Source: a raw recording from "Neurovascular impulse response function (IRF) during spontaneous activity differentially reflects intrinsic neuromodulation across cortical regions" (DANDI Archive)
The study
The authors use widefield imaging of spontaneous activity in dorsal cortex of awake, head-fixed mice to ask whether coupling between neuronal activity and haemodynamics depends on neuromodulation (norepinephrine, acetylcholine).

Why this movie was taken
It is one of many resting-state recordings pairing calcium, a neuromodulator sensor and haemoglobin with arousal measures; not chosen for its content. Female Thy1-jRGECO1a mouse Thy1_260, window over one hemisphere, anterior up (may be rotated or mirrored), implanted electrode array. Left: neuronal calcium (jRGECO1a). Middle: acetylcholine (GRAB-ACh). Right: total haemoglobin (blood volume; dilation brightens). Grey is each pixel's clip median; brighter is more. The calcium ring is fixed, not a wave. Single cells are not resolved. 54 s, 0.3 s per frame; middle and right sampled every 0.6 s with interpolation between. Ranges: calcium -8.0 to +10.8%, GRAB -3.0 to +4.5% dF/F, haemoglobin ±2.0 µM. Corrected for haemoglobin absorption (vessel artefacts can remain), smoothed; motion and bleaching uncorrected. No scale, no stimulus. Whisking was raised mostly at 4-24 s; body movement was greatest at 4-8 and 10-14 s; pupil rose from 67 to about 76% of eye diameter.

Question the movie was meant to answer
How do calcium, acetylcholine and blood volume vary over the cortex and time at rest, and how do they relate to each other and to behaviour?

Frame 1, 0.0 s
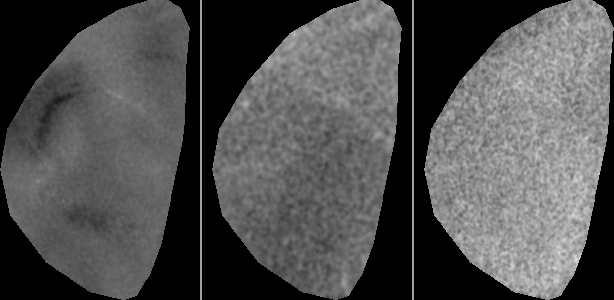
Dorsal cortex of an awake mouse is idling here without a stimulus, and three linked processes are being read across one hemisphere. Thy1-driven jRGECO1a reports pooled calcium from excitatory neurons, mostly pyramidal cells and their dendrites and axons, so it tracks regional spiking and synaptic drive. GRAB-ACh reports acetylcholine, released in cortex mainly by basal forebrain axons, whose firing is known to rise with whisking, movement and pupil dilation. Total haemoglobin reports blood volume. In other work, active neurons, interneurons and astrocytes relax arteriolar muscle and blood volume rises a second or so later, while norepinephrine can constrict the same vessels. The experiment asks whether arousal changes that coupling.

At this moment, before the strongest whisking and movement, neurons sit near or slightly below their median activity, with lower calcium in an anterolateral arc and a posterior patch; the arc may belong to the fixed ring, so I would not read it as a wave. Acetylcholine is lower over posterior and medial cortex than anteriorly. Blood volume is modestly above its median, most clearly posteromedially. Vessels are thus fuller where neither calcium nor acetylcholine is high, possibly a residue of activity before the clip, though one frame cannot show that.

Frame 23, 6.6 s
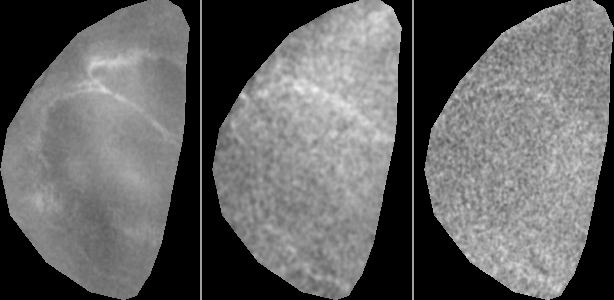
Cortex moves from idling into an aroused state as whisking and body movement begin at about 4 s. Before that, excitatory neurons in posterior cortex, probably visual, fire a brief synchronous burst at 1.8–2.1 s, over by 2.4 s. Its isolation suggests a local spontaneous event rather than general arousal. With movement, calcium rises centrally and medially at 5.4 s, dips by 6.0 s and climbs across most of the window by 6.6 s, probably reflecting motor and sensory feedback drive. The fixed ring and lines rise and fall with nearby tissue, so they exaggerate its activity rather than mark separate firing.

Acetylcholine dips across the window at 3.0 s, most in central-medial and posterior cortex, then climbs, most strongly in anterior and central-medial cortex, consistent with basal forebrain axons recruited by movement; in other mice these axons respond 0.1–0.2 s after facial movement (PMC10238096). The bright line in GRAB-ACh is probably vessel residue.

Blood volume drops until 1.8 s, then recovers, first posteriorly by 3.0 s and widely by 5.4–6.0 s, before easing slightly. That early posterior recovery fits local neurovascular coupling after the burst, but the rise spreads well beyond the site, so a broader vascular influence is also likely.

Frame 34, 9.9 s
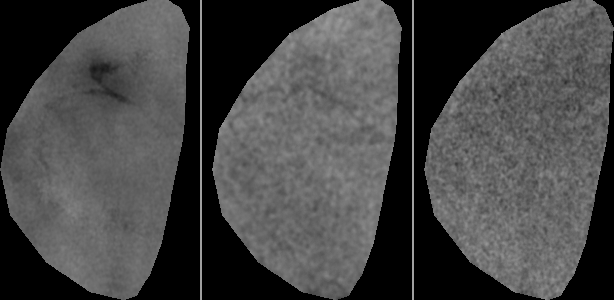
Neurons across the whole window engage during the first movement bout, and acetylcholine release crests with them before both wane. Calcium averages about 3% above median from 7.2 to 8.4 s, in smooth tissue on both sides of the ring as well as on it, so widespread firing is credible and the ring only exaggerates it. Activity is back to baseline by 9.3 s apart from a small posterolateral patch, probably sensory cortex, which fades by 9.9 s.

GRAB-ACh peaks at 7.8 s, about 2.6% above median and strongest anteriorly, then falls to about 0.8% at 9.0–9.6 s. Movement has paused by then and whisking has roughly halved, so either could be setting basal forebrain output.

Blood volume does the opposite: it falls everywhere by about 1.1 µM within 1.2 s, lowest anteriorly at 7.8 s, then recovers partly. Arousal-related norepinephrine may be constricting arterioles against the dilating drive, but norepinephrine is not measured here. The speed and near-mirror timing also fit motion or imperfect haemoglobin correction, which could exaggerate the acetylcholine peak.

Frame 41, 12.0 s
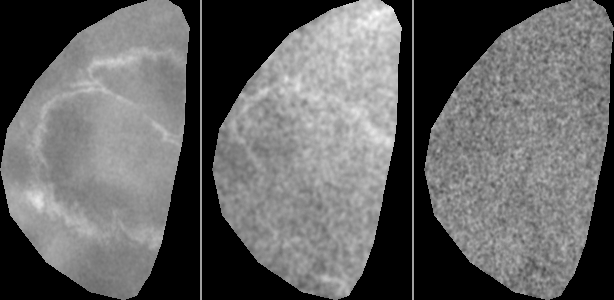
Neurons re-engage during the second movement bout, first in a focal posterolateral patch and then more widely. Calcium sags about 2% below median across the window at 10.2–10.5 s and has recovered by 11.4 s, when central-medial cortex is raised and a compact posterolateral patch is bright. The patch persists to 12.0 s and precedes the ring's brightening, so local firing, perhaps in lateral sensory cortex, is plausible. By 12.0 s most of the window is raised; the ring and anterior lines go from low to high with the tissue beside them, exaggerating a shared recovery rather than carrying a wave.

Acetylcholine stays low from 10.2 to 11.4 s, then is high by 12.0 s, especially anteriorly, as calcium also climbs. Movement is known here only as an average over 10–12 s, so release may begin with movement late in that window or lag behind it.

Blood volume rises from 10.2 to 11.4 s and eases to near median by 12.0 s. The rise could be delayed dilation after the 7–9 s calcium increase or recovery from constriction. It opposes acetylcholine at the last step, so motion or correction crosstalk may shape both signals.

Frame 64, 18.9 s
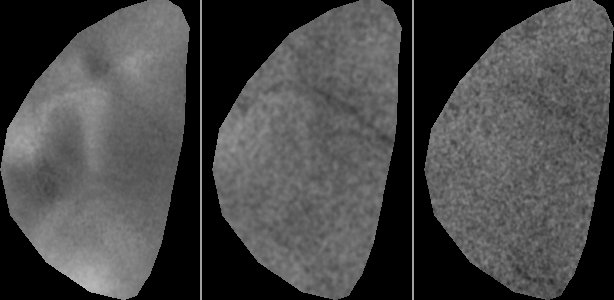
Excitatory activity and acetylcholine reach their strongest shared peak so far in the second movement bout, then subside. At 12.6–12.9 s calcium averages 5–6% above median over the window, highest centrally and medially. GRAB-ACh reaches about 3.4% at 12.6 s, and more anteriorly, where the display nearly saturates. Both fall by 13.8 s, with a smaller acetylcholine rebound at 14.4–15.0 s. GRAB-ACh stays above median until 18.6 s and reaches it by 18.9 s, while movement has mostly stopped and whisking is weaker, consistent with basal forebrain drive following arousal.

Neurons then become regionally patterned, probably following separate local inputs. Posterior calcium is low at 15.6–16.2 s; lateral cortex is active from 16.8 s, strongest at 18.3–18.6 s, then splits into high and low patches at 18.9 s with posterior cortex raised. An anterolateral spot at 15.6–16.5 s may be local firing, but lies where a fixed line exaggerates change.

Blood volume falls by 12.6 s and stays below median, so the large calcium rise is not followed by filling. Sustained arousal-related constriction could oppose local dilation. At 18.6 s blood and acetylcholine both dip, so crosstalk cannot be the sole explanation.

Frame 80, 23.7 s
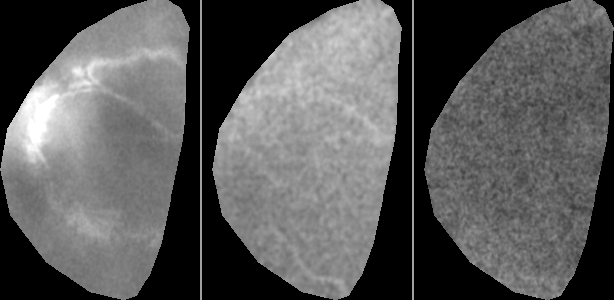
Neurons fall briefly quiet across the window, then lateral cortex fires in bursts, while blood fills the cortex over about 3.6 s and empties faster as acetylcholine returns. Calcium drops nearly 3% below median at 19.2 s. Lateral cortex is then high at 19.8–20.1 s, low at 20.4–21.0 s, active again with a posterior patch at 21.3 s and quiet by 22.2 s. At 23.7 s smooth lateral tissue on both sides of the ring rises 5–7%, so firing, perhaps in whisker sensory cortex, is credible and the ring exaggerates it. Such brief bursts are resolvable: in Thy1-jRGECO1a mice the sensor loses half its signal in 0.11–0.18 s (PMC6181368).

Blood volume climbs from its low at 18.6 s to a window-wide peak at 22.2 s, strongest anteriorly, a plausible pace for dilation or release from constriction, and is below median by 23.4 s. It rises far beyond the active patches, so local neurovascular coupling alone does not explain it.

GRAB-ACh is lowest at 21.6 s, near median at 22.2 s and raised by 23.4 s, most strongly anteriorly. Movement is small and whisking modest then, so movement cannot be its sole driver. The renewed mirror with blood again allows crosstalk or motion.

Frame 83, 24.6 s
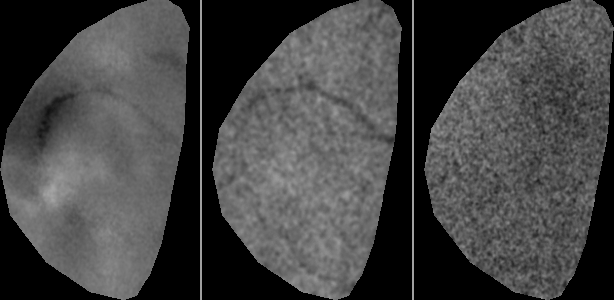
A lateral cortical burst ends, and acetylcholine release crests and falls, as the main whisking period closes. Lateral neurons are still strongly active at 24.0 s, in tissue outside the ring as well as on it, then fall below median by 24.3–24.6 s. That is slow enough for jRGECO1a in Thy1 mice, where half the signal is lost in under 0.2 s (PMC6181368), so withdrawn synaptic drive after the burst is plausible. A posterolateral calcium patch is faint at 24.3 s and clear at 24.6 s beside a quieter area behind it, probably local firing, possibly in whisker sensory cortex.

GRAB-ACh is highest at 24.0 s, especially anteriorly and laterally, and near median by 24.6 s. Basal forebrain axons falling silent with whisking could explain this, but the signal falls alongside calcium and a vessel-like line turns dark with it, so crosstalk or vessel residue may contribute.

Blood volume is low at 24.0 s and recovers slightly in anterior and lateral cortex by 24.6 s, while central-medial tissue stays low and posterior tissue empties further. That uneven change is not a simple mirror of acetylcholine, and it is too early to credit to the new patch.

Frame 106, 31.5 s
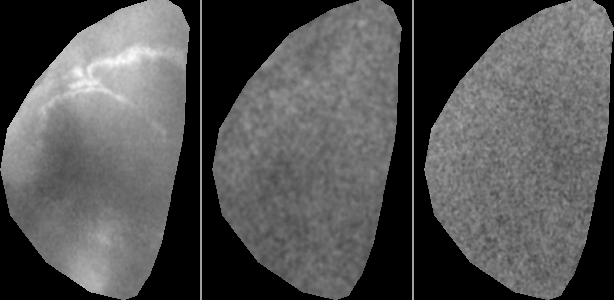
With the main whisking period over, excitatory neurons pass through window-wide quiet and then fire in brief, separate regional bursts. Calcium sinks almost 3% below median at 25.2 s and again at 26.4 s, probably through withdrawn synaptic drive. Lateral cortex, possibly whisker sensory, then fires strongly at 28.5–28.8 s and again at 30.6 s, with weaker central activity at 27.3–27.6 s. Posterior cortex is quiet at 29.1–29.4 s but active by 30.9 and 31.5 s, perhaps in visual areas. Anterior tissue also rises at 31.5 s, with bright fixed lines exaggerating it.

Acetylcholine falls to a low at 26.4 s, mainly anteriorly and posteriorly, recovers to median by 27.0 s, is low again at 30.0 s and slightly raised at 31.2 s. Reduced basal forebrain firing fits waning arousal, but not the rebounds.

Blood volume is low at 25.2–25.8 s together with acetylcholine, which argues against a simple mirror. It nears median by 27.0 s, dips at 28.2–28.8 s, is slightly raised at 30.0 s and falls back by 31.2 s. The 30.0 s rise is strongest anteriorly and laterally and comes about 1.5 s after the lateral burst, so neurovascular coupling may contribute.

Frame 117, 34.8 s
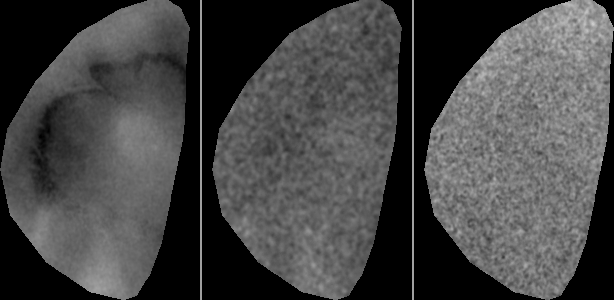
Excitatory activity now shifts from lateral to posterior cortex, with faint local GRAB-ACh rises alongside it. Lateral calcium rises at 32.7 s and condenses into a posterolateral patch at 33.0 s. A curved posterior band follows at 33.6 s with tissue behind it also raised, and posterior cortex is active again at 34.5 s; a compact patch at 34.2 s lies mainly on the ring and is less secure. Relayed activity from whisker sensory toward visual areas is possible, but so are separate events. A central-medial area stays moderately raised from 33.3 to 34.5 s, so local firing there is credible. At 34.8 s lateral tissue is 3–4% below median and the dark ring exaggerates that quiet.

GRAB-ACh is low anteriorly but slightly raised posterolaterally at 33.0 s and posteriorly at 33.6 s. Regionally targeted basal forebrain release could do this, as could optical crosstalk from jRGECO1a.

Blood volume rises from about 32.4 s in anterior cortex only, by about 0.4 µM, while lateral and posterior tissue stays near or slightly below median. Local neurovascular coupling to the lateral and posterior episodes explains that poorly; release of vascular tone as arousal wanes is possible, though it again mirrors low anterior GRAB-ACh.

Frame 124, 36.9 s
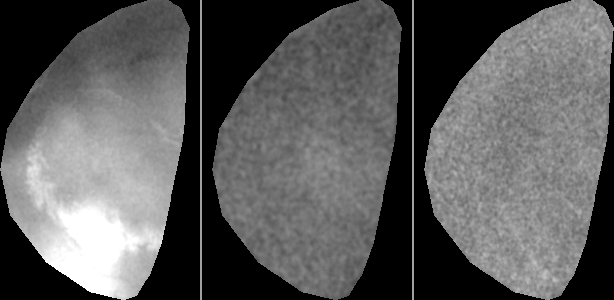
Excitatory neurons swing between regional quiet and synchronous firing, ending in the strongest posterior calcium rise of this interval. Central-medial activity persists to 35.4 s alongside a posterior crescent, while lateral cortex is quiet. The lateral edge then fires strongly at 35.7 s and less at 36.0 s, as the posterior activity settles. By 36.6 s posterior cortex is about 3% below median with lateral cortex active again, and by 36.9 s posterior calcium exceeds the display limit. A burst after brief synaptic withdrawal, probably in visual areas, fits jRGECO1a's fast rise. It reaches smooth tissue to the posterior edge, well beyond the ring, so synchronous firing is a better reading than a local artefact, although the ring sharpens its border.

GRAB-ACh follows the calcium pattern, raised centrally and posteriorly at 35.4 s and lower posteriorly at 36.6 s. Such rapid matching makes optical crosstalk a serious alternative to regionally targeted release; the interpolated 36.9 s value cannot test the burst.

Blood volume is near median at 35.4 s and rises slightly by 36.6 s, a little more posteriorly, about a second after the posterior crescent. Any dilation driven by the new burst would come later.

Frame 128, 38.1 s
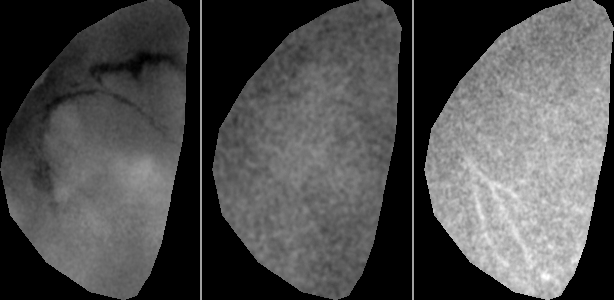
Posterior cortex completes the strongest broad burst of the clip so far, and blood begins to refill it within about a second, the order and place expected of neurovascular coupling. Excitatory calcium dips at 37.2 s, then at 37.5 s rises 6–10% across posterior, lateral and central-medial tissue, staying high at 37.8 s and returning near median by 38.1 s. It fills smooth cortex on both sides of the ring, so synchronous firing is likely and the ring merely exaggerates it. The dip and return within 0.3 s are within the sensor's speed, since Thy1-jRGECO1a signals halve in 0.11–0.18 s (PMC6181368). Anterior cortex and the lateral edge stay below median, so the event is regional rather than global arousal.

Total haemoglobin is about median at 37.2 s and climbs by 37.8 s, most in posterior tissue; branching posterolateral vessels emerge with it and stand out by 38.1 s. They brighten along their length without paired dark edges, so pial vessels, probably arteries, are dilating.

GRAB-ACh rises centrally and posteriorly at 37.2–37.8 s. Regional acetylcholine release could do this, but its match to calcium keeps crosstalk likely. It rises without an inverse blood-volume change, so haemoglobin correction alone explains it poorly.

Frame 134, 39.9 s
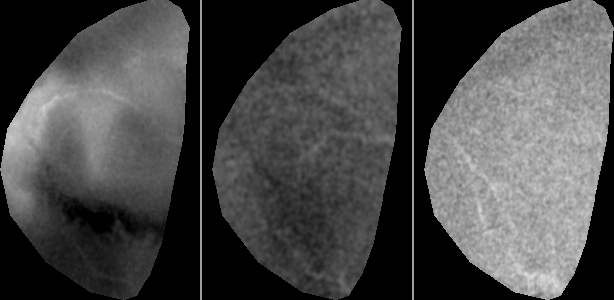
Blood volume peaks 1–1.5 s after the posterior burst, as the neurons that fired fall silent. Total haemoglobin reaches about 0.9 µM above median at 38.4–39.0 s, and about 1.4 µM posteriorly, while anterior cortex barely changes. Branching vessels are sharpest then, appear as dark lines in calcium at 38.7 s as extra absorbing blood would, and lose about half their contrast by 39.6 s as the tissue also empties. This graded rise and fall supports regional dilation and recovery, though a dark line beside one vessel at 39.6 s leaves some motion possible.

Excitatory activity moves forward: calcium is raised across central-lateral cortex at 38.4 s, then breaks into lateral, central and posteromedial patches at 38.7 s, the last persisting to 39.0 s, perhaps visual. By 39.6–39.9 s calcium is 4–6% below median across posterior tissue to its edge, consistent with withdrawn synaptic drive, and the ring deepens the dark band, while lateral cortex is active.

GRAB-ACh falls by 38.4 s, most strongly posteromedially where blood rises most, and remains low posteriorly. Reduced acetylcholine release, less calcium crosstalk or imperfect haemoglobin correction could explain this.

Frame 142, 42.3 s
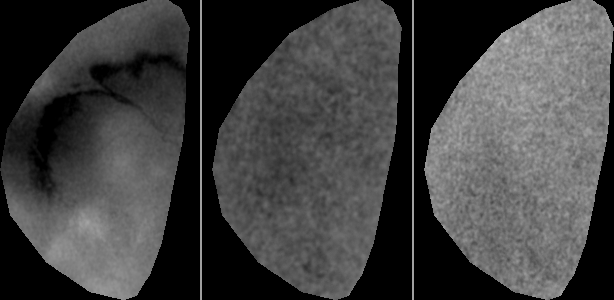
Posterior cortex loses blood during a spell of reduced neuronal activity, as delayed neurovascular coupling would predict. Posterior calcium is about 6% below median at 40.2 s and again at 41.1 s, and stays at least 2% low between those dips and until 42.0 s. Blood volume declines steadily, from about 0.3 µM above median at 40.2 s to median by 42.0 s, and slightly below it posteriorly, while anterior cortex stays fuller. The branching vessels fade with the tissue and are gone by 40.8 s, consistent with vessels returning to resting calibre.

Excitatory activity then shifts from lateral and central areas toward posterior cortex. A central strip persists to 40.2 s and an anterolateral patch spans 41.4–42.0 s, both plausible local firing. From 41.7 s lateral cortex falls quiet, reaching 5–6% below median in smooth tissue by 42.3 s, with the ring blacker still. A compact posterior patch, perhaps visual, becomes active at 42.3 s, with posterior tissue slightly above median.

GRAB-ACh partly recovers by 41.4 s, then falls laterally alongside calcium. Reduced release or calcium crosstalk could explain this; with blood volume also falling, the earlier mirror fails here.

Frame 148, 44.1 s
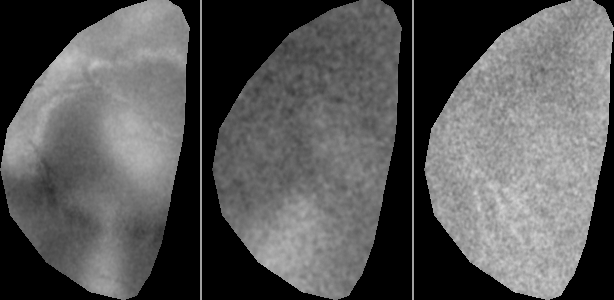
Posterior cortex, probably visual, goes through the sequence expected of neurovascular coupling: excitatory neurons become active first, and blood returns a second or so later. The compact posterior calcium patch is present from 42.3 s, and tissue behind the ring joins it in bursts at 42.9–43.2 s and again, more strongly, at 43.8 s. The collapse by 44.1 s is within the sensor's speed, since Thy1-jRGECO1a signals halve in 0.11–0.18 s (PMC6181368), so repeated local firing is credible, with the ring exaggerating its size. The lateral rim alternates between high and low every frame; that could be rhythmic firing too fast to follow at this sampling, or movement. Central-medial neurons form a clear patch at 44.1 s.

GRAB-ACh rises over the posterior patch by 43.2 s and spreads further back at 43.8 s, while anterior cortex stays low. Regional basal forebrain release could do this, but calcium crosstalk remains possible, and the interpolated 44.1 s value cannot separate them.

Posterior blood volume climbs from just below median at 42.6 s to about 0.7 µM at 43.8 s, and the branching vessels faintly reappear, consistent with arterial dilation. Refilling extends beyond the patch, so local firing may not be its only cause. Posterior blood and acetylcholine rise together, against a simple correction mirror.

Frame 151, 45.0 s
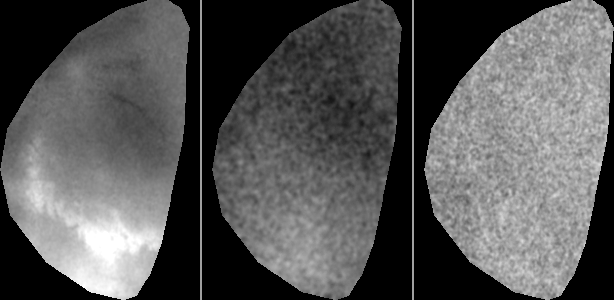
Excitatory drive withdraws from central-medial cortex while neurons fire laterally and, in two pulses, posteriorly. The central-medial calcium patch condenses at 44.4 s, weakens by 44.7 s and is below median by 45.0 s, a graded loss that fits local firing ending. A lateral patch, possibly whisker sensory cortex, extends inside the ring at 44.4–44.7 s and has gone there by 45.0 s. Posterior, probably visual, neurons are active at 44.4 s and more strongly at 45.0 s, when smooth tissue behind the ring is 7–9% above median; the ring exaggerates the border, but the event extends well beyond it.

GRAB-ACh falls anteriorly and medially by 45.0 s, including where calcium went quiet, while posterior cortex stays high. Regionally reduced acetylcholine release or calcium crosstalk could explain this.

Blood volume evens out about 0.5 µM above median as anterior cortex refills and the posterolateral vessels fade a little. That refilling follows the earlier central-medial activity, as neurovascular coupling would allow, but it also mirrors falling GRAB-ACh, so correction crosstalk remains possible.

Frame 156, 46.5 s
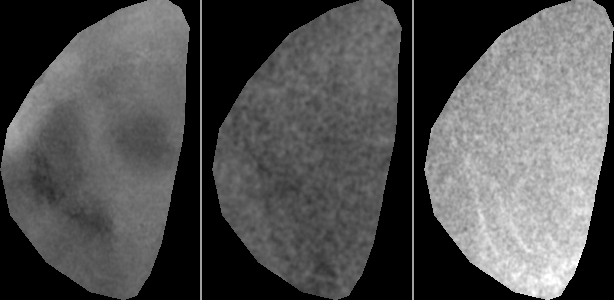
Posterior cortex refills with blood as its neurons quieten, again in the order neurovascular coupling predicts. Posterior calcium drops by two thirds within 0.3 s of its 45.0 s peak, as fast as jRGECO1a in Thy1 mice allows (PMC6181368), lingers to 45.6 s and is below median by 46.5 s. Total haemoglobin climbs by 45.6 s to about 1.4 µM above median posteriorly at 46.2 s, and the branching posterolateral vessels reappear and sharpen within the brighter tissue. The lag of about 1.2 s after the last posterior burst fits arterial dilation.

Excitatory neurons in a lateral and a central-medial area seem to fluctuate together. Both are raised at 45.3 s, weaker at 45.6 s, strongly raised at 45.9 s and low by 46.5 s. Shared thalamic or cortico-cortical drive could do this. The ring darkens as the tissue beside it falls, exaggerating the posterolateral quiet.

GRAB-ACh falls posteriorly while anterior cortex recovers, leaving an even, slightly low level. Basal forebrain release may be waning posteriorly, but the loss also follows calcium and mirrors posterior blood, so crosstalk remains possible.

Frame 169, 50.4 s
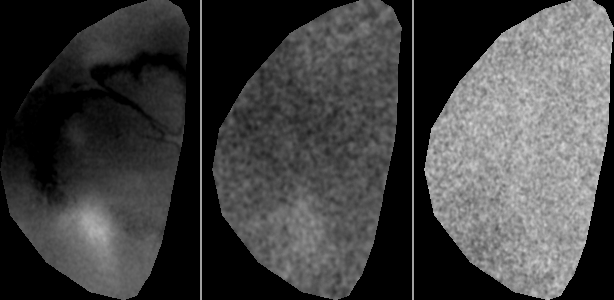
Blood volume shifts from posterior to anterior cortex about a second after neuronal activity does the same, as neurovascular coupling predicts. Posterior neurons fall quiet from 46.8 s, reaching 6% below median at 47.1 and 48.3 s, while anterior and lateral cortex bursts at 47.7 s, in smooth tissue as well as on the ring and lines that exaggerate it. Blood is then fullest anteriorly and down to about median posteriorly at 48.6–49.2 s, before evening out. The branching vessels fade with posterior tissue and are gone by about 47.4 s.

Activity then collapses more widely. Central-medial and posterior calcium are slightly raised at 49.2 s, but by 50.4 s most of the window is at its lowest level so far, with lateral and anterior tissue 4–8% below median, consistent with a near-global withdrawal of drive. Only a compact posterior patch, perhaps visual, stands out, plausible local firing amid that silence.

GRAB-ACh is low posteriorly at 48.6 s and anteriorly at 49.2 s, and rises slightly over the patch at 50.4 s. Local release or calcium crosstalk could explain this. Anterior acetylcholine is low at 49.2 s where blood is high, so correction error remains possible.

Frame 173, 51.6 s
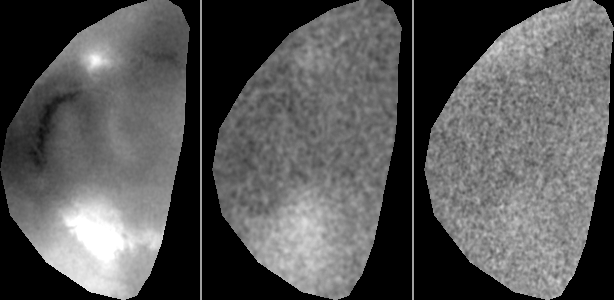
Posterior excitatory neurons, probably visual, are recruited into a strong synchronous event while lateral cortex stays silent. Their patch weakens at 50.7 s, as central-medial calcium recovers, then rebuilds from 51.0 s and becomes intense by 51.6 s, when smooth tissue behind the ring is 5–9% above median. Stepwise growth over about 0.9 s, reaching the posterior edge, fits recurrent local firing, perhaps driven by thalamic input; the ring exaggerates its brightest core. Lateral tissue remains about 5% below median, so the event is regional. An anterior spot is bright at 51.0 s, fades at 51.3 s and is back at 51.6 s; jRGECO1a could follow that, but it sits where a fixed line exaggerates change, so it is weak evidence.

GRAB-ACh is near median posteriorly at 51.0 s, then rises more than 2% there by 51.6 s. It follows calcium closely, so crosstalk is a serious alternative to local acetylcholine release.

Blood volume falls from its raised level at 50.4 s to nearer median, following the preceding widespread quiet, and is fullest posteriorly at 51.6 s. It is therefore not low under the acetylcholine peak. Any dilation driven by the burst's peak would come later.

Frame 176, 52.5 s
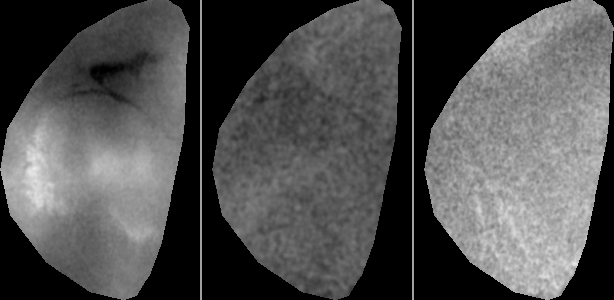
Posterior cortex fills with blood about 0.6–0.9 s after its neurons were active, the order neurovascular coupling predicts. Total haemoglobin rises first posteriorly by 52.2 s, to about 0.9 µM there, then more widely, and branching posterolateral vessels reappear by 52.5 s, consistent with arterial dilation. Filling beyond the active site suggests a broader vascular influence too.

Excitatory activity moves forward as the posterior burst ends. Posterior calcium falls from its 51.6 s peak to about 3% at 51.9 s and below median at 52.2 s, within the speed of jRGECO1a in Thy1 mice (PMC6181368). Lateral and central-medial cortex is 5–6% above median at 51.9 s, below median at 52.2 s and partly raised again at 52.5 s, with a posterolateral area staying active throughout. Such alternation could be rhythmic cortical firing faster than this sampling resolves, though movement is not excluded.

GRAB-ACh loses its posterior rise by 52.2 s. Release may have ended, but the fall follows calcium and opposes rising blood, so crosstalk or correction error probably contributes.

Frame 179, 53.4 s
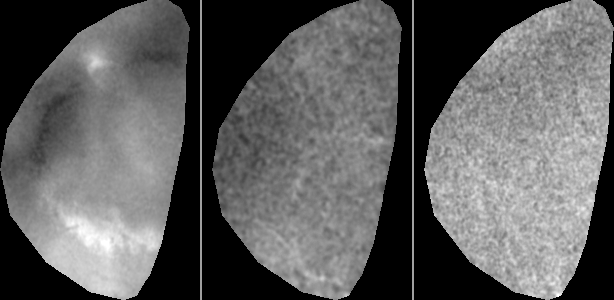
Posterior cortex, probably visual, swings from quiet to a synchronous burst while lateral cortex stays near its median. Posterior calcium sinks to a compact low at 52.8–53.1 s, consistent with withdrawn synaptic drive, then jumps to 6–7% above median by 53.4 s in smooth tissue reaching the posterior edge. Synchronous firing is therefore plausible, and the ragged band on the ring exaggerates it. Central-medial neurons are active at 52.8 s, quiet at 53.1 s and active again with the posterior burst, so the two areas may share drive. The anterior spot and dark lateral strip lie on fixed lines and add little.

GRAB-ACh, low posteriorly at 52.8 s, rises posteriorly and medially by 53.4 s while lateral cortex stays near or below median. Both are measured samples, but the match to calcium keeps crosstalk as likely as regional release.

Posterior tissue stays modestly full, and the branching vessels, clear at 52.8 s, weaken only partly by 53.4 s, consistent with dilation outlasting the previous burst. That blood precedes the new rise, so it cannot be its consequence.

